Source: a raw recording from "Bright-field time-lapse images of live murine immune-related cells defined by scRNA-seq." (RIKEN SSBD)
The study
The depositors filmed single live mouse cells in bright field (Nikon Ti2-E, 20x objective), then isolated each with an automated cell picker and profiled it by single-cell RNA sequencing, which gave its type. One set covers three cell lines (T cell, leukemia, hematopoietic progenitor); the other covers primary peripheral blood mononuclear cells (CD4+ T, CD8+ T and B cells).

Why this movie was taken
It is one of many in the blood-cell set, a collection pairing live images of single cells with a sequencing-defined type. It was not chosen for any event and may be uneventful. This cell was typed as a CD4+ T cell. Single greyscale panel, one focal plane, no fluorescent marker; brightness is optical contrast and depends on focus. 30 frames, 1 min apart, 0 to 29 min. Field 32 x 32 µm, enlarged 4x (0.08 µm per pixel as shown), fixed contrast, no frames dropped or averaged. The crop appears re-centred on the cell in each frame (inferred), so travel across the dish cannot be read. No treatment, stimulus or control is recorded; medium, temperature and substrate are unknown.

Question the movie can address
What do the outline, size and internal texture of this cell look like over 29 min, and do they change?

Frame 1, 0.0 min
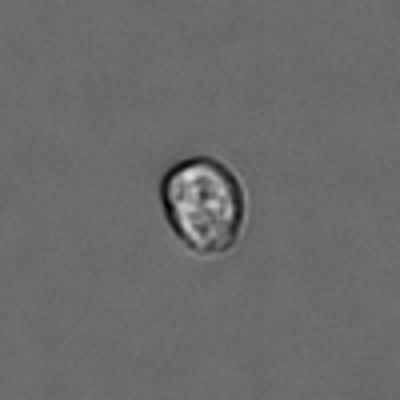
This is a single mouse CD4+ T cell from blood, typed by sequencing after filming. A resting cell of this kind is mostly nucleus: compact chromatin fills much of its volume, and a thin shell of cytoplasm holds a few mitochondria, the centrosome and small vesicles. Under the membrane, an actin cortex tensioned by myosin II tends to round the cell, while intermediate filaments such as vimentin help it resist deformation. In other work, chemokine or adhesive contact breaks this symmetry, giving an actin-rich front and a contractile rear, the uropod, within minutes. With no stimulus recorded, the movie probes only the cell's baseline behaviour: whether cortex and contents stay still or remodel over 29 minutes.

The cell now measures roughly 6.5 by 8 µm, the size expected of a small, unactivated lymphocyte, and its continuous boundary suggests an intact membrane. It is not a relaxed sphere: it is ovoid, narrowing to a blunt end where the rim is thinner and slightly notched. That end could be a weak protrusion, a retracting rear or simply a tilted, thinner part of the cell; one frame cannot decide. The mottled interior probably combines clumped chromatin with overlying organelles, which bright field cannot separate.

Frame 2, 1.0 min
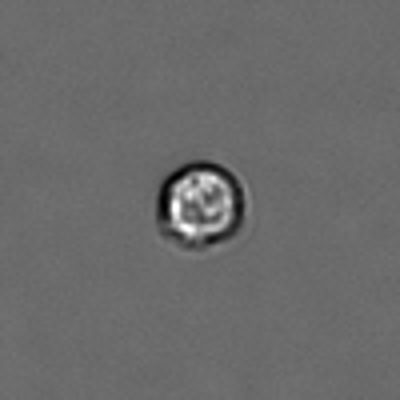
The T cell has rounded within one minute, so its outline is not held in a fixed shape. Its long axis shortens from about 8 to 7 µm while its width grows only slightly, giving a nearly circular main body. One likely cause is the actomyosin cortex pulling the tapered end in and pushing the contents into a more compact, taller shape. The thicker rim fits steeper sides, though a focus shift would also thicken it. Alternatively, a loosely attached ovoid cell could have rolled so that its long axis tips toward the viewer. The texture inside is completely rearranged, which fits rolling or nuclear rotation as well as deformation.

A thin, uneven lip remains on the side where the narrow end was, now offset to one flank and lying outside the compact body. This is probably a small region of nucleus-free cytoplasm, either ruffling or being withdrawn. Whether it is a front or a rear remains open, since travel cannot be read.

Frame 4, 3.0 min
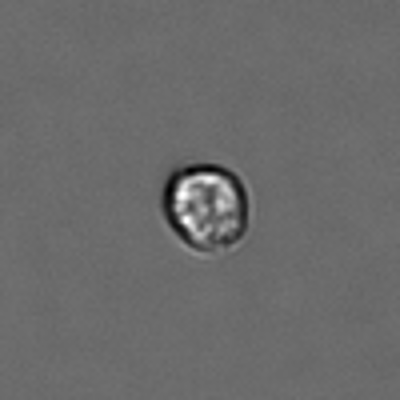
The T cell finishes withdrawing its lip and then becomes oval again, so rounding is a passing state rather than a resting shape. By 2 min the lip is nearly gone and the rim is an almost even circle about 7 µm across. The paired dark patches inside, probably chromatin clumps with overlying organelles, keep much the same arrangement from 1 to 2 min, turned by perhaps 15°. This argues against a large roll during that minute and favours local withdrawal, probably by actomyosin contraction.

By 3 min the cell is roughly 6.8 by 7.7 µm, with a flattened flank and a thin, broken rim at one end, partway around from the old lip. The cortex may have weakened or assembled actin there, letting cytoplasm bulge outward. The thin rim alone is weak evidence: the rim has been darkest toward the same side of the field since 0 min while the contents rearranged, so uneven lighting probably contributes. The interior pattern has also changed, so a roll remains possible. Alternating shapes suggest live remodelling, but not a stable front and rear.

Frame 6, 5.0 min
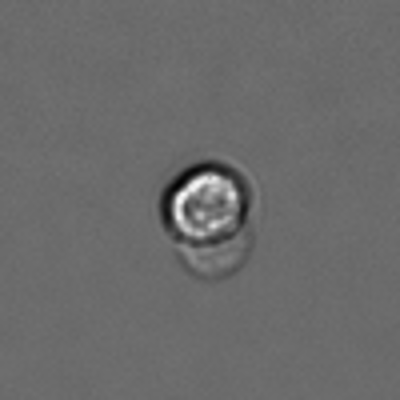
The T cell gathers into a compact, nearly round body, about 7 µm across at 4 min, and shows no clear protrusion of its own. The pale lobe beside it, reaching about 2.6 µm beyond its edge at 4 min and 2.8 µm at 5 min, is best read as a faint second image of the same cell. Its margin repeats the body's curve at nearly full width, and the grain of the empty background falls on that side as the lobe strengthens, as happens when two exposures are averaged together.

A lamellipodium, a pressure-driven bleb or a watery blister of damage is therefore not needed to explain it. What the lobe may report is displacement: the cell, or the alignment of the two exposures, shifted by nearly 3 µm between them. A loosely held or moving lymphocyte could do that, but the interval is unknown, so no speed follows. The flattened flank at 5 min lies where the two images overlap and is not good evidence of a new shape.

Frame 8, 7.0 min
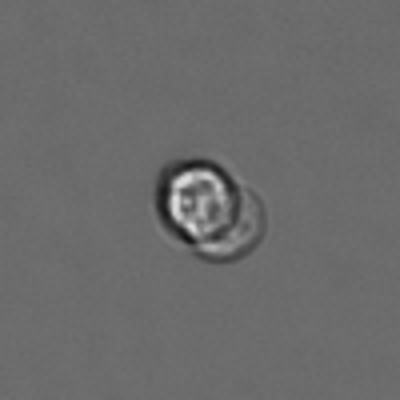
The T cell stays compact while its second image strengthens and swings around it, so this is a record of displacement rather than of a travelling protrusion. The offset is about 3 µm at 6 min and 2.4 µm at 7 min, and its direction turns by roughly 30–40°. The weaker image now shows a distinct margin and some interior detail, and a fainter copy of the internal pattern is found at the same offset. The small dark spot in the lobe is therefore probably a repeat of the cell's own contents rather than a lone organelle. No actin edge or redistributed cytoplasm is needed.

From 5 to 6 min the internal patches match well after a turn of about 30°, so the nucleus, or the whole cell, probably rotated while its texture survived. By 7 min the pattern is no longer matched, though the overlap of two images hampers comparison. Rotation with little change of outline fits a round, loosely held cell, rolled by flow or by its own movement; the frames cannot say which.

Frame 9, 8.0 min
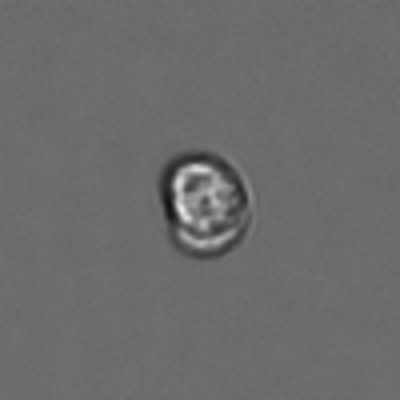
The T cell remains a compact body of roughly 7 µm, now shown as two overlapping images only about 2 µm apart. The bright crescent is where the weaker image projects past the stronger one. Its dark rim and bright inner band repeat the cell's own edge, and the same internal pattern recurs at the same offset. The overall length of about 8.8 µm is therefore mostly offset, and the fall from nearly 10 µm records smaller displacement rather than a lobe being drawn in by myosin.

The two images are now close to equal in strength, about three parts to two, so the mottled interior is a mixture and its rearrangement cannot be assigned to the nucleus. The bulge on one flank is likewise unreliable. Nothing here indicates swelling or loss of contents. A smaller offset could mean that the cell moved more slowly between exposures, that they were closer in time, or that they were better aligned.

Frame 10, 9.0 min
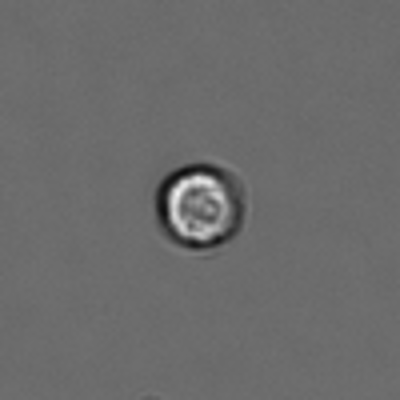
The T cell is a nearly circular body about 7 µm across, because its two images now almost coincide. The crescent seen at 8 min disappears without any sign of a retracting edge, so the smaller outline reports a cell that hardly shifted between exposures, not a protrusion withdrawn or cytoplasm gathered in. The background grain is still reduced, which shows that two exposures are still being combined even though the cell looks single.

This frame gives a trustworthy size: about the same as at 2 min, with no swelling or shrinkage. The thick rim, bright inner ring and compact central group of patches fit a rounded lymphocyte whose nucleus lies near the middle. One sector of the rim stays pale and blurred, probably from a small remaining mismatch between the images; a thin patch of cytoplasm would look similar. A rounded shape with no front fits a tensioned actomyosin cortex, though neither actin nor myosin was imaged.

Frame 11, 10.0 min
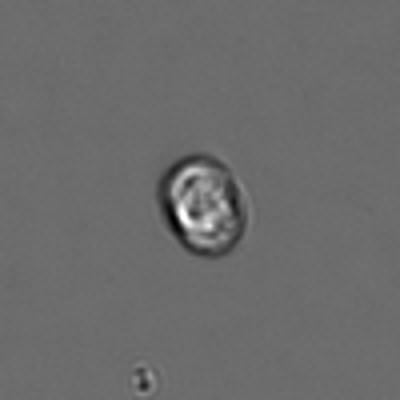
The T cell has probably not elongated: it is a compact body imaged twice with a shift of about 1.7 µm. The apparent ovoid of roughly 8.6 by 6.4 µm becomes about 6.9 by 6.4 µm when that shift is removed. Both ends carry rims of similar darkness, each about half a normal rim, and the internal pattern repeats at the same offset. The dark flanks are where the two rims overlap, so they do not show cortical squeezing, and the paler cap is part of the second image rather than cytoplasm cleared of the nucleus.

A small particle enters the view and is also seen twice, with a weaker and a stronger spot about 1.1 µm apart. It shifts in a similar direction to the cell, so imperfect alignment of the exposures may account for some of the offset. It lies at least 1 µm closer to the cell than at 9 min, when the edge of view cut it off, so the cell may be moving toward it.

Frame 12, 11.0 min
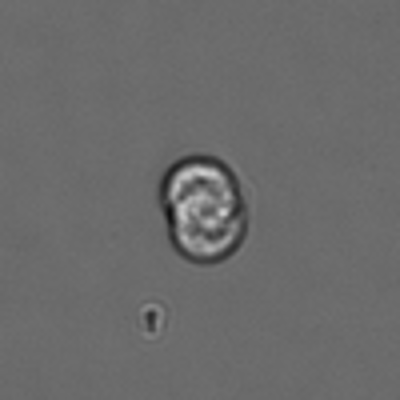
The T cell keeps a round body of about 6.7 µm; its two lobes are two images of the same cell about 2.2 µm apart, not halves separated by a contractile band. The lobes are equally wide, their outer rims are each about half as dark as a single cell's, and the internal mottling repeats at exactly the lobe spacing. The shallow waist is where two circles cross. No nucleus passing through a constriction and no division is shown.

The small particle now lies about 5 µm closer along one axis than at 10 min. If it is fixed to the dish, the cell travelled about 5 µm in that minute. In other work, cytotoxic T cells in zebrafish embryos crawled at about 7 µm per minute (PMC7028084), so active crawling is possible. But this cell is rounded and shows no leading edge or tail, so rolling or drifting with the medium is at least as plausible. One particle cannot exclude the debris moving instead.

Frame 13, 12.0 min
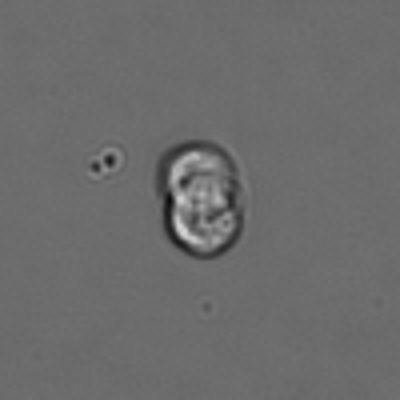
The T cell is still a round body of about 6.6 µm, now imaged twice with nearly equal weight and the largest clear offset so far, about 3 µm. The apparent length of 9.7 µm is the body plus that offset, so the larger outline is not flattening, stretching or growth. The mottled block at the waist is where both images overlap, and the repeated pattern on each side comes from one nucleus seen twice.

The particle is doubled in the same near-equal proportion, but its two spots are only about 1.1 µm apart and lie along a different axis. Misalignment of the exposures would shift both objects alike, so at least one of them moved independently; a cell shifting on its substrate would do this.

If this is the particle seen at 11 min, it has passed some 13 µm along the cell's flank in one minute, in nearly the same direction as before. The cell is then probably moving fast across the dish, by crawling or by drift, or the particle is loose.

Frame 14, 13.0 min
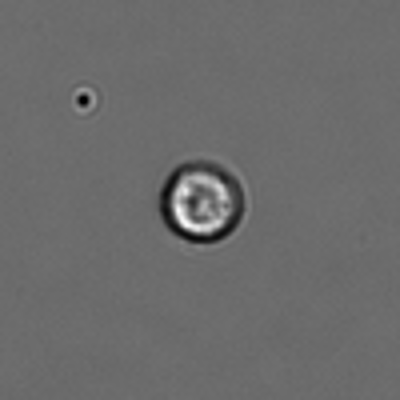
The T cell appears as one compact, round body about 6.6 by 7.0 µm because the two exposures now coincide; there is no waist to relax and no pair of lobes to merge. The size matches the single-cell width at 11 and 12 min once the offset is removed, so the cell probably kept its shape and volume throughout. One undivided body with a central mottled group, probably the nucleus, gives no support to division.

The paired particle has also become a single, full-strength dot, so neither object shifted noticeably between exposures here. Over the minute, however, this dot and a fainter speck on the other side of the cell move by the same amount and in the same direction, about 5.3 µm. Two separate specks moving together suggest that the cell, with the view centred on it, is travelling past a fixed background. Crawling and passive drift remain open: the round outline shows no leading edge or uropod, which a crawling T cell usually has.

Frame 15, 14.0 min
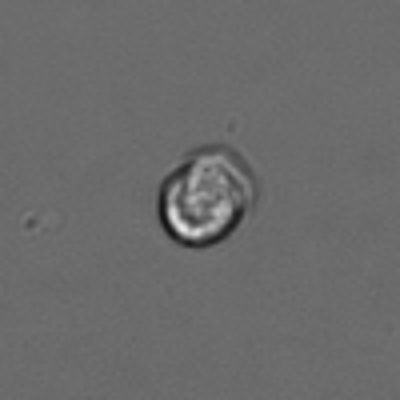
The T cell remains compact; the broad apron at one side is a second, weaker image of it, shifted by about 2 µm. The apron's outer margin is a faint cell rim. Its inner ridges lie where the second image's rim and bright inner ring cross the body, and the internal texture repeats at the same offset. The weaker image has about a quarter of the total strength. A lamellipodium or a shift of organelles into a protrusion is therefore not supported; the overall length of about 8.5 µm reduces to roughly 6.5 µm without the offset.

The second image now lies on the opposite side from those of 4 to 8 min. This need not mean a reversed movement, because the two exposures may have exchanged roles as the stronger and weaker one.

The sharp dot has left the view and different faint specks have entered, so this minute gives no measure of travel. The cell's round contour and unchanged width, about 7 µm, indicate no lasting change in size.

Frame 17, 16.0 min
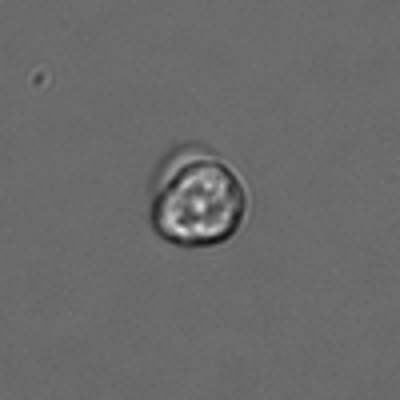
The T cell keeps a round to slightly angular body while moving past its surroundings, and neither minute shows a protrusion that can be trusted. At 15 min the two exposures nearly coincide and the cell is about 7 µm across. At 16 min a weak second image, about a fifth of the total strength, lies some 2 µm away and makes the smooth flap beside the flattened flank. The flap looks featureless mainly because the second image is faint, so it is no evidence of organelles being kept out, as in a bleb. The flattened flank may be genuine or a product of the overlap.

Three specks around the cell shift together by about 3.7 µm from 14 to 15 min, and two of them by about 8.1 µm from 15 to 16 min, all in nearly the same direction. The cell is therefore probably travelling steadily across the dish at several micrometres per minute. Crawling could reach this speed, but a rounded cell without front or tail could also be carried or rolled by flow.

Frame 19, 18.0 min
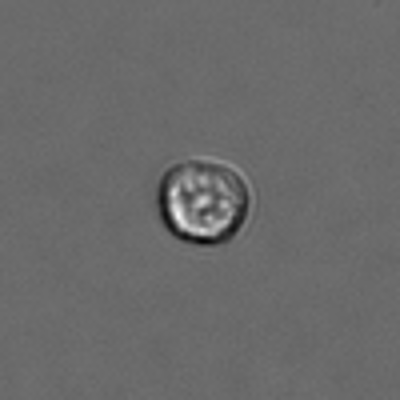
The T cell stays round and single through 17 and 18 min while its faint second image fades away. At 17 min the flap some 3 µm out is that image, now only about a seventh of the total strength; its rim and the opposite body rim add up to one normal rim. The body's near-perfect circle therefore does not show myosin squeezing fluid into a bleb. The dark nub on the adjacent flank lies where the second image crosses the body's rim, so it is probably not a withdrawn corner.

By 18 min no flap is visible and the body is about 7.1 by 7.5 µm, including its dark rim. The background grain is nearly back to its starting level, although a very weak second image may still contribute to the double contour on the former flap side.

Two specks again move together, by about 5.8 µm from 16 to 17 min, and one moves at least 8 µm from 17 to 18 min. The cell keeps travelling in the same direction, by crawling or by drift.

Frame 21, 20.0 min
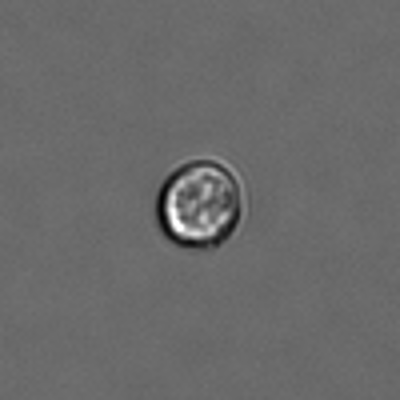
The T cell makes at most a small bulge and loses it again, so its outline is active without a full protrusion. By 19 min one flank forms a blunt corner over paler, streaked cytoplasm. By 20 min the corner is gone and the cell is a smooth, slightly oval body. Local actin assembly or yielding of the cortex could push cytoplasm out briefly, followed by myosin-driven recoil; a small roll that turned an uneven part of the cell through the edge would look similar.

The thick, dark rim and bright inner band lie on broadly the same side of the field as at 13 min and since, even though the contents rearrange every minute. That side is therefore more likely set by uneven lighting or by the cell's place in the optical field than by a steeper flank or a lasting rear. For the same reason, the mottled contents cannot be said to gather toward it. Overall size hardly changes, which argues against swelling or shrinkage.

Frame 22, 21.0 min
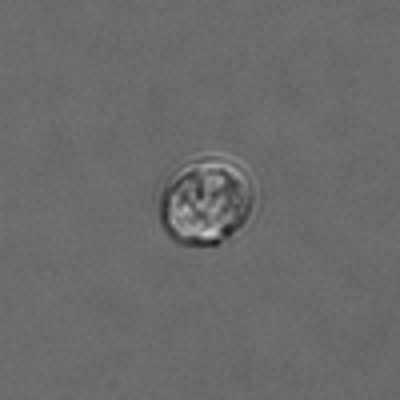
The T cell changes its apparent height or its distance from the focal plane, because its rim weakens nearly all round: the average rim contrast falls by more than half between 20 and 21 min. A cell that flattens would lose rim contrast in this way, but so would one that lifts or sinks slightly. The outline becomes a modest oblique oval, and its area at the rim does not rise, so spreading is not established. The pale shelf outside the dark inner contour lies on the side where the rim was already faint, and it could be a thin layer of cytoplasm or an out-of-focus edge.

The sharp notch in the rim, with its two dark ends offset like a step, is a more local change. It sits where the rim was slightly irregular at 20 min, so a small crease in the membrane or a fold at the edge of a bulge is likely. A dark groove running inward may be another fold or an indentation of the nucleus, which bright field cannot distinguish.

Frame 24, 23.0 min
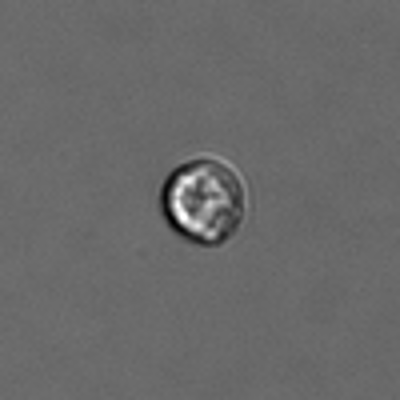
The T cell loses its notch and regains a sharper outline, so the faint, stepped edge of 21 min was a passing state. By 22 min the notch has closed into a continuous rim, as expected of a shallow crease, but the whole rim is still weak. By 23 min its average contrast has risen by about three quarters, while the area inside it changes by only about 5%. A taller, more rounded cell would explain this; a return toward the focal plane would explain it equally well. Cortical tightening is therefore possible, not shown.

The thick, dark rim returns on the same side as at 19 and 20 min, although the interior has rearranged since. This again points to lighting fixed to the field rather than to a flank of the cell that has steepened. On the other side a faint double contour and a dark arch remain, perhaps folded membrane. One end forms a blunt corner near the closed notch, so the cell is not yet a simple sphere. Turning could contribute to the changing contents.

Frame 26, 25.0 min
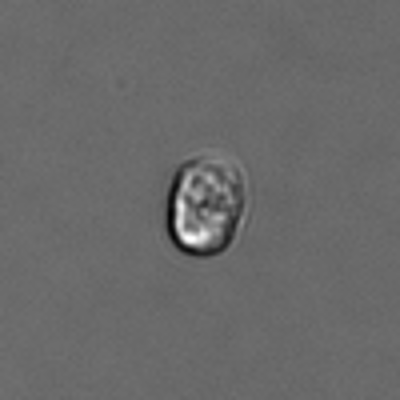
The T cell may spread a thin apron and then elongates, and here the background grain is normal, so a second exposure does not explain the shapes. At 24 min a pale margin extends roughly 1–1.5 µm past the mottled body and curves around the former blunt corner. Small dark spots line its base, perhaps organelles or folds held back from the thinnest cytoplasm. Actin-driven spreading or local cortical yielding could produce it, although the margin lies on the side where the rim is usually faint, so lighting and focus may exaggerate it.

By 25 min the apron is gone and the cell is an ovoid of about 6.3 by 7.9 µm, much like its shape at 0 min. Cortical contraction could have drawn the margin in and squeezed the mottled contents, probably including the nucleus, along the new axis; a roll that brings a long axis into view would look similar. The dark rim still faces broadly the same side of the field, so it does not mark a front or rear.

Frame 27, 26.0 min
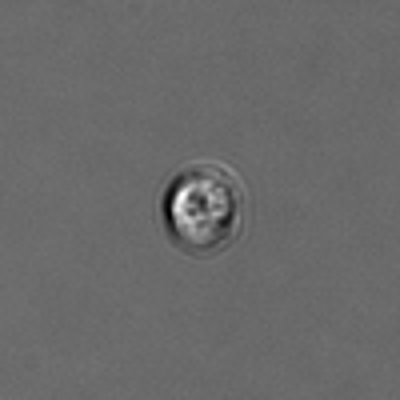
The T cell no longer shows the elongated outline of 25 min; its mottled contents form a compact, central body of about 5.7 by 6.4 µm, and its overall length falls to roughly 7.5 µm. The rim becomes the faintest of the movie on average, with a pale margin and concentric contours around much of the body. The cell has therefore probably changed its height relative to the focal plane. It may also have spread a shallow skirt of cytoplasm as cortical tension gathered the nucleus and organelles inward, but an out-of-focus edge alone could give this picture.

A short dark patch on one flank may be a membrane fold or the edge of the compact body. What remains of the dark rim lies on its usual side of the field, so its weakening at one end says little about polarity. The shortening within one minute shows that the elongation was not a stable, polarized form; tipping onto one end remains an alternative to contraction.

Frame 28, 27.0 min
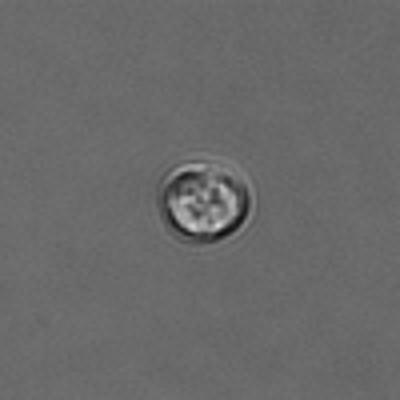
The T cell returns to a slightly oval body of roughly 6.7 by 7.1 µm with a clearer rim, so the compact, faint-edged form of 26 min also lasted only about a minute. Its former long axis has shortened and it is now a little wider across that axis. Cortical actomyosin tension could have drawn in a skirt of thin cytoplasm, but the rim's average contrast more than doubles at the same time, so a return toward focus accounts for at least part of the change.

A thick, dark rim runs around nearly half the cell, mostly on the side that has been darker for many minutes, and is not good evidence of a newly steepened end. At the opposite end a pale band about 0.5 µm wide lies outside a broken inner contour, either a shallow shelf or the lighter side of the same shading. The mottled contents have a new pattern, as expected if the nucleus and organelles were turned or squeezed, or if a different depth came into focus.

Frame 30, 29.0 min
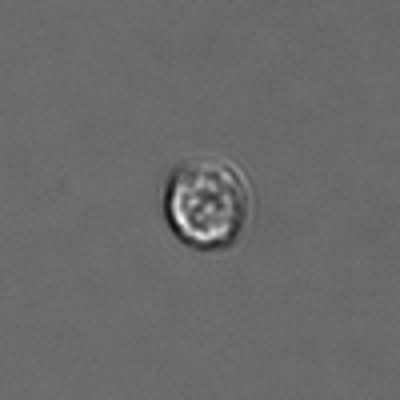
The T cell ends the movie still changing its outline modestly. At 28 min it is an oblique oval of about 6.6 by 7.4 µm with one flank straightened; by 29 min it is about 6.7 by 7.5 µm along a different axis. One flank shows a double contour, perhaps a thin cytoplasmic shelf or membrane fold. The mottled contents, likely mainly nucleus, look more centrally grouped; turning and focus could explain part of this. The dark rim keeps broadly the same side of the field, which probably reflects lighting rather than polarity.

Over 29 minutes the cell alternates between round and mildly oval forms, without lasting swelling, loss of contents, division or a stable front. The large lobes of 4–17 min are double images of it, but the lip at 1 min, the elongation at 25 min and probably the apron at 24 min belong to the cell. This fits a live cell with a pliable cortex that is loosely held or rolling. The shared movement of nearby specks suggests that it also travelled, whether by its own effort or carried by the medium is unknown.

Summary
This CD4+ T cell stays a compact, single body that alternates between round and mildly oval outlines without forming a lasting front and rear. A tensioned actomyosin cortex probably rounds it, though no molecule was imaged. The ovoid cell rounds by 1–2 min, drawing in a small lip, and is oval again at 3 min. The apparent lobe at 4–8 min, two-lobed form at 10–12 min and flaps at 14 and 16–17 min are two overlaid exposures of the same cell, shifted by about 2–3 µm. The two rims share the contrast of one, the internal pattern repeats at the lobe spacing in the clearest frames, and the background grain falls as it does when images are averaged. When the images coincide, at 9, 13 and 15 min, the cell is about 7 µm and round. Nearby specks pass together at roughly 4–8 µm per minute from 12 to 18 min, so the cell probably travels, by crawling or drift. After 18 min single exposures return: a corner at 19 min, a notch at 21 min, a possible apron at 24 min and an elongated form at 25 min. It ends slightly oval.

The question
The movie answers this partly. The outline does change, but modestly: ovoid at 0 min, round at 2, oval at 3, notched at 21, about 6.3 by 7.9 µm at 25, slightly oval at 29. Lengths of 8.5–10 µm at 5–17 min include the image offset and are not cell lengths. In the clear single views the area inside the rim stays near 27–32 µm², with no lasting trend; volume cannot be measured in one focal plane. The mottled texture changes in most minutes, but it persists from 1 to 2 min and, turned by about 30°, from 5 to 6 min, so some of the change is rotation. Focus and field-fixed shading of the rim explain part of the rest. No lasting swelling, loss of contents or division is visible.

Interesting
1. The cell seems to travel while staying round. Up to three specks shift alike from one minute to the next, in a steady direction, and the zone of averaged background sweeps past the same way. Confidence is high for relative motion and low for its cause. Film uncropped with fixed beads and free tracer beads, and test whether blocking actin assembly stops the cell.

2. The internal pattern turns by about 30° from 5 to 6 min with little change in outline. The whole cell could roll, or the nucleus turn within it. Confidence is moderate for the turn, low for which. Image a nuclear dye and a surface label together every few seconds.

3. The apron at 24 min and the elongation at 25 min occur in single exposures and are the best candidates for active remodelling. Confidence is moderate for the elongation and low for an actin-driven apron. Image F-actin and membrane in 3D, then inhibit Arp2/3 or myosin II. Comparing non-adhesive and ICAM-1-coated surfaces would test whether contact provokes it.

